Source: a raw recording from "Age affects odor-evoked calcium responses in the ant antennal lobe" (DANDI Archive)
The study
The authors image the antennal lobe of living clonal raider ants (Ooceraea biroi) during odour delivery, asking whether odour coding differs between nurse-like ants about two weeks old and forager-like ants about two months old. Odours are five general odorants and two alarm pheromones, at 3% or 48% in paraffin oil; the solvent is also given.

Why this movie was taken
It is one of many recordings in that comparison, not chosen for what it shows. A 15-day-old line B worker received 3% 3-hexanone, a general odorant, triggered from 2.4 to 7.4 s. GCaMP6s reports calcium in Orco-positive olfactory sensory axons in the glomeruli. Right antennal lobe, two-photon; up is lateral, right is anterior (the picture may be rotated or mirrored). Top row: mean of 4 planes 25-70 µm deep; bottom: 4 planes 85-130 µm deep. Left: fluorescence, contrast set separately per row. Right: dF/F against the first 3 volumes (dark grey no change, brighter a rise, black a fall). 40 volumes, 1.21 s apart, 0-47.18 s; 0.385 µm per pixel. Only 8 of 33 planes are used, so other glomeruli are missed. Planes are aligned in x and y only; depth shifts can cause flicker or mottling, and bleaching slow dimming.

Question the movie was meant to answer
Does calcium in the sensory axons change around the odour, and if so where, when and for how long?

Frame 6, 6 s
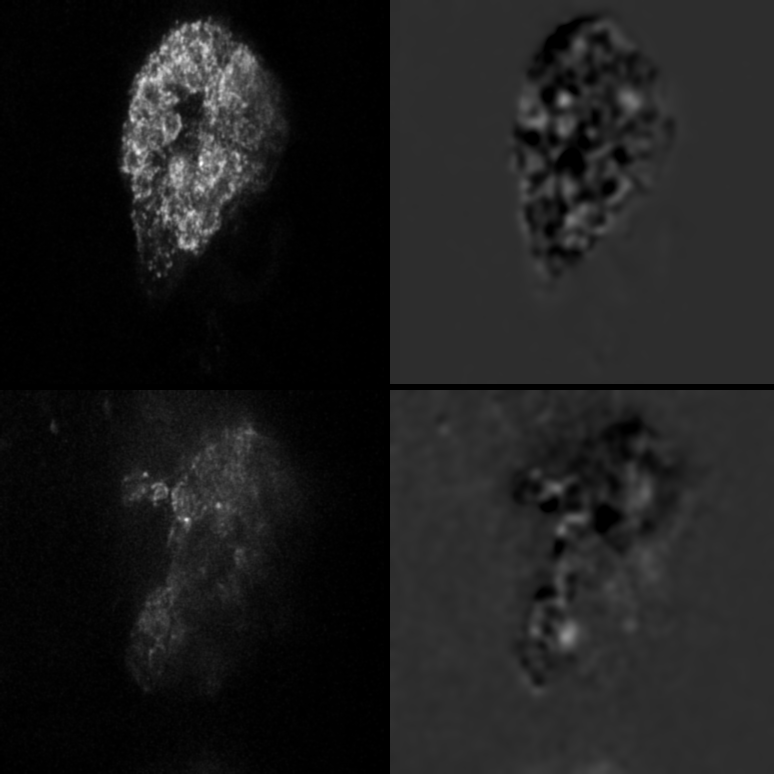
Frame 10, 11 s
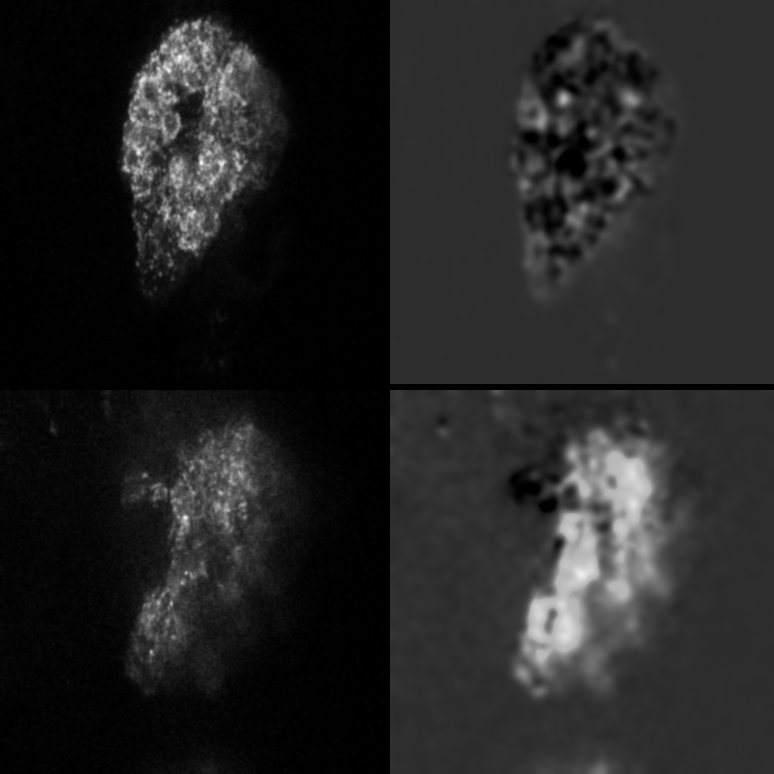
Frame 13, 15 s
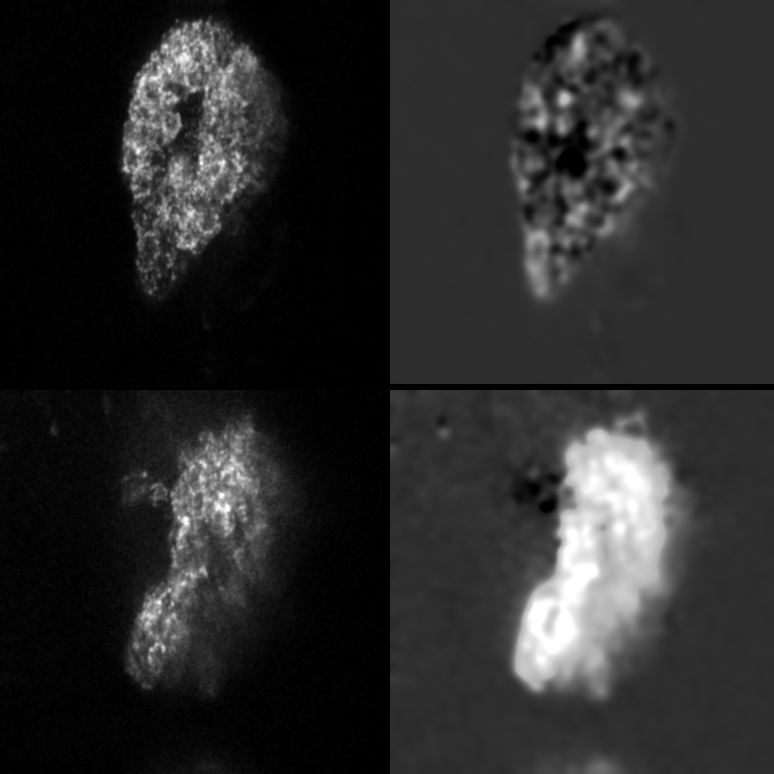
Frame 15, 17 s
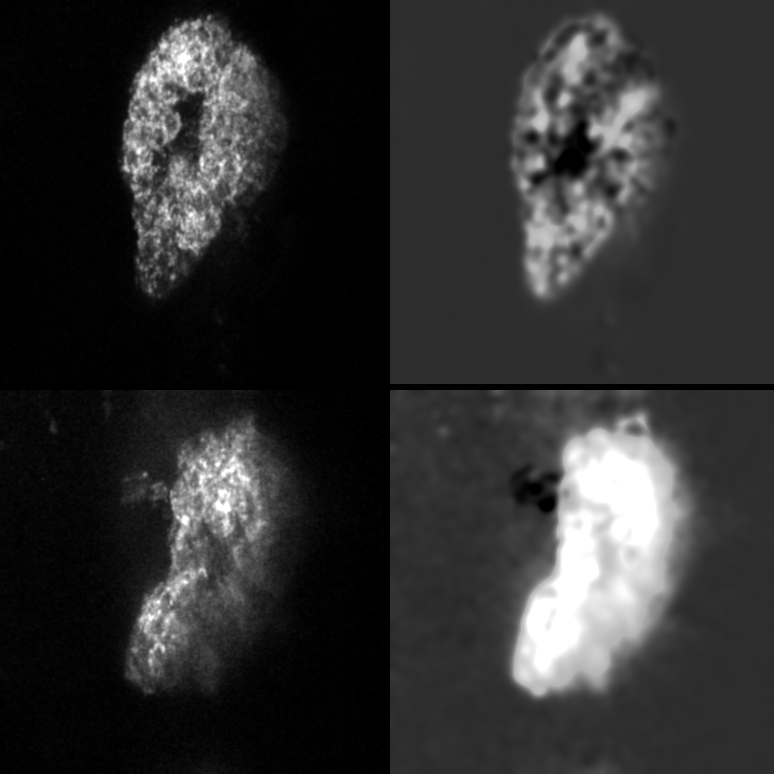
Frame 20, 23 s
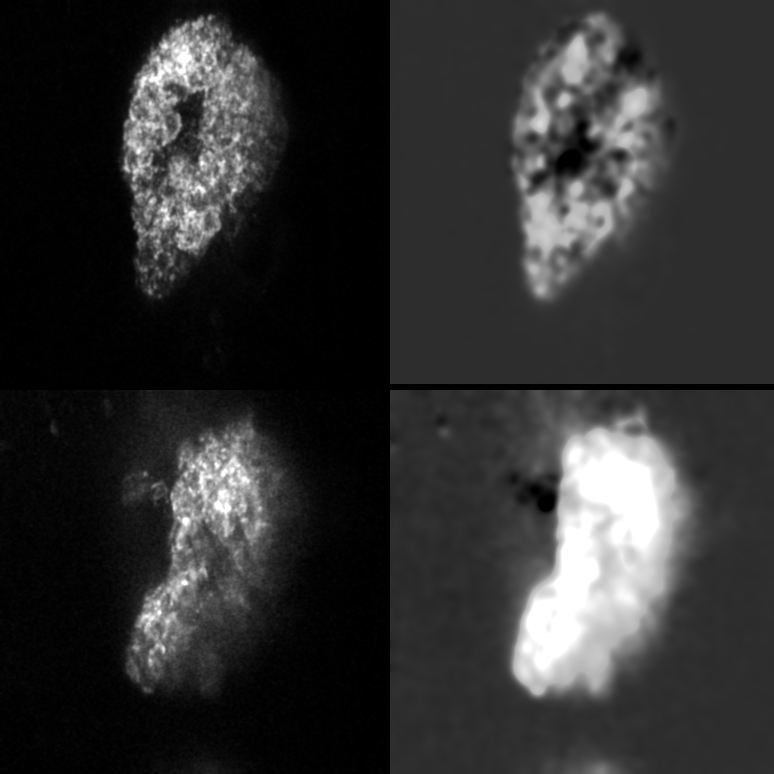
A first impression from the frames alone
Lobe-wide deep rise keeps growing after a 5 s odour and stays near twice rest to the end. Seen: deep fluorescence climbs from 6-7 s, fuses into one rise by 15 s, reaches about three times rest at 17-18 s, and is still about twice rest at 47 s. The puncta mostly keep their pattern during the climb, and the surroundings stay nearly flat. Known: a dilute odorant normally recruits a subset of glomeruli, and receptor current wanes after odour offset. Inference: calcium is held high across many receptor types by self-sustaining firing, lingering odour, failed ion clearance or a seizure-like depolarisation. The shift at 6 s means that brighter tissue entering the planes could contribute.

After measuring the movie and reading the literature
Ketone puff triggers a widespread, late-growing calcium rise
In one recording of a young ant given a five-second puff of a ketone odour, the calcium signal rose across more than nine-tenths of the deep smell-nerve area imaged, kept growing for about nine seconds after the puff should have ended, and was still twice its resting level half a minute later.

No static co-label, odour sensor, solvent trial or full depth stack is available, so the cause of this signal is untested. What can be counted is this.

In one recording, deep receptor-axon fluorescence starts up at about 7-8 s, reaches 3.2 times rest at 16.9 s, holds to about 28 s and ends at 2.15 times. It covers 94% of 47 deep tiles; a posterior cluster of puncta does not join. A broad rise outlasting the odour appears in 3 of 4 3-hexanone movies, from two ants, and in 0 of 2 movies with other odours. The late growth appears in 1 of 4.

Could movement have made it? The brain jerks at frame 6 and never returns to place, the jerk map correlates with the late map (r = 0.51), and the fine pattern changes. The same ant's alarm-pheromone jerks were smaller in the deep planes and still gave up to 11%. So displacement contributes. It is unlikely to be the main cause. In this ant's other 3-hexanone trial the shallow tissue came back into place by frames 13-18 while the deep signal stayed raised over 64% of the lobe, in a similar map (r = 0.58). Deep tissue after the rise does not resemble shallow tissue (r = -0.01), and the average depth gradient would need about 45 um. The posterior cluster held its pattern during the climb, though not by frame 40.

Could the processing have made it? Each row is a mean of four planes 15 um apart, so it cannot separate individual glomeruli in depth, and 'nearly everywhere' is breadth in projection. Averaging does not create a threefold gain; saturation is under 1% and the surround is nearly flat. The clip is all 40 volumes, but the rise has not finished decaying when it ends.

Most of this is ordinary for the odorant. The paper reports very broad 3-hexanone responses in young ants at 48%, and its peak window falls mostly after valve closure. Decay constants are alike in the three broad trials, 29-33 s over one window, which argues against failed clearance peculiar to this trial. No front is seen, though a fast one would be missed.

What is left is one trial at 3% whose largest step comes at 15.7 s, against 7.3 and 8.5 s in the other two broad trials, with the shallow row about 2 s behind. Late or lingering odour explains it at least as well as recruitment among axons, a mechanism proposed from mosquito wiring and not tested here.

Verdict: observation confirmed with one spared cluster; calcium well supported by exclusion; mechanisms undecided.

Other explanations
1. Brighter tissue moving in (about 0.1 as main cause). For: frame 6 jerk, r = 0.51 jerk map, no return to position, unsampled planes between the sets. Against: restored-position test in the other trial, no likeness to shallow tissue, about 45 um needed, both rows gain. It adds mottling.
2. Odour late or lingering at the antenna (about 0.45 as the cause of the late growth). For: late onset (deep t20 10.9 s against 4.8 s in another ant), abrupt end, 1 of 4 trials. Against: nothing direct. Not testable here.
3. Recruitment among sensory neurons, by electrical coupling or axo-axonal excitation (about 0.2). For: near-synchronous acceleration, shallow row about 2 s later. Against: seen in 1 of 4 trials; a rising dose or higher thresholds give the same. Not testable here.
4. Failed clearance or damage (about 0.1). Against: it declines at 29.8 s, like the two smaller responses (29.4, 32.8 s).
5. Seizure-like or spreading depolarisation (about 0.07). Against: no front (plane-fit R2 at most 0.06), a spared cluster. A front faster than 1.21 s sampling would be missed.
6. Display, projection, averaging: see report; excluded as the source of the rise.

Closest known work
Nearest, opened: PMC11265976 (source). Same line, age class and odorant, broad response in young ants. Left as new: broadness at 3%, and late growth in one trial; neither is described in the text read, though supplements were not seen.
PMC10334690: tried, not in the open collection, so the earlier imaging paper is unchecked.
PMC2841603 (opened, passages): carpenter ant projection neurons, some maxima several hundred ms after a 1 s odour, return over seconds. Different cells and far shorter.
PMC5960692 (opened, passages): fly receptor-axon calcium outlasting a 10 s odour; single glomeruli.
PMC6581506 (opened, passages): fly receptor-axon calcium sustained during long odours; odour still present.
PMC13567756 (opened, primer) and PMC13561330 (abstract only): recurrent synapses among mosquito CO2 axons; a candidate mechanism, one glomerulus, not tested here.
PMC13733831 (abstract only): synchronous sawtooth calcium events in receptor neurons of both antennae in O. biroi pupae near eclosion; spontaneous.

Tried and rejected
Travelling wave: no direction in timing maps. Focus shift as main cause: pattern correlations, xy shifts, posterior cluster, restored-position test, likeness to shallow tissue and depth gradient. Late acceleration in the other movies, same metric: absent in the three 3-hexanone movies; in 16041424 the largest step is a noisy 0.07 at 29 s. Earlier claim corrected: the alarm-pheromone jerks are not comparable in size and reach 11%, not 6%, within the main movie's mask. Trial order is unknown (only the main session name is in the record), so adaptation or potentiation cannot be tested. Searches on seizure-like events and supersustained firing gave no closer match.

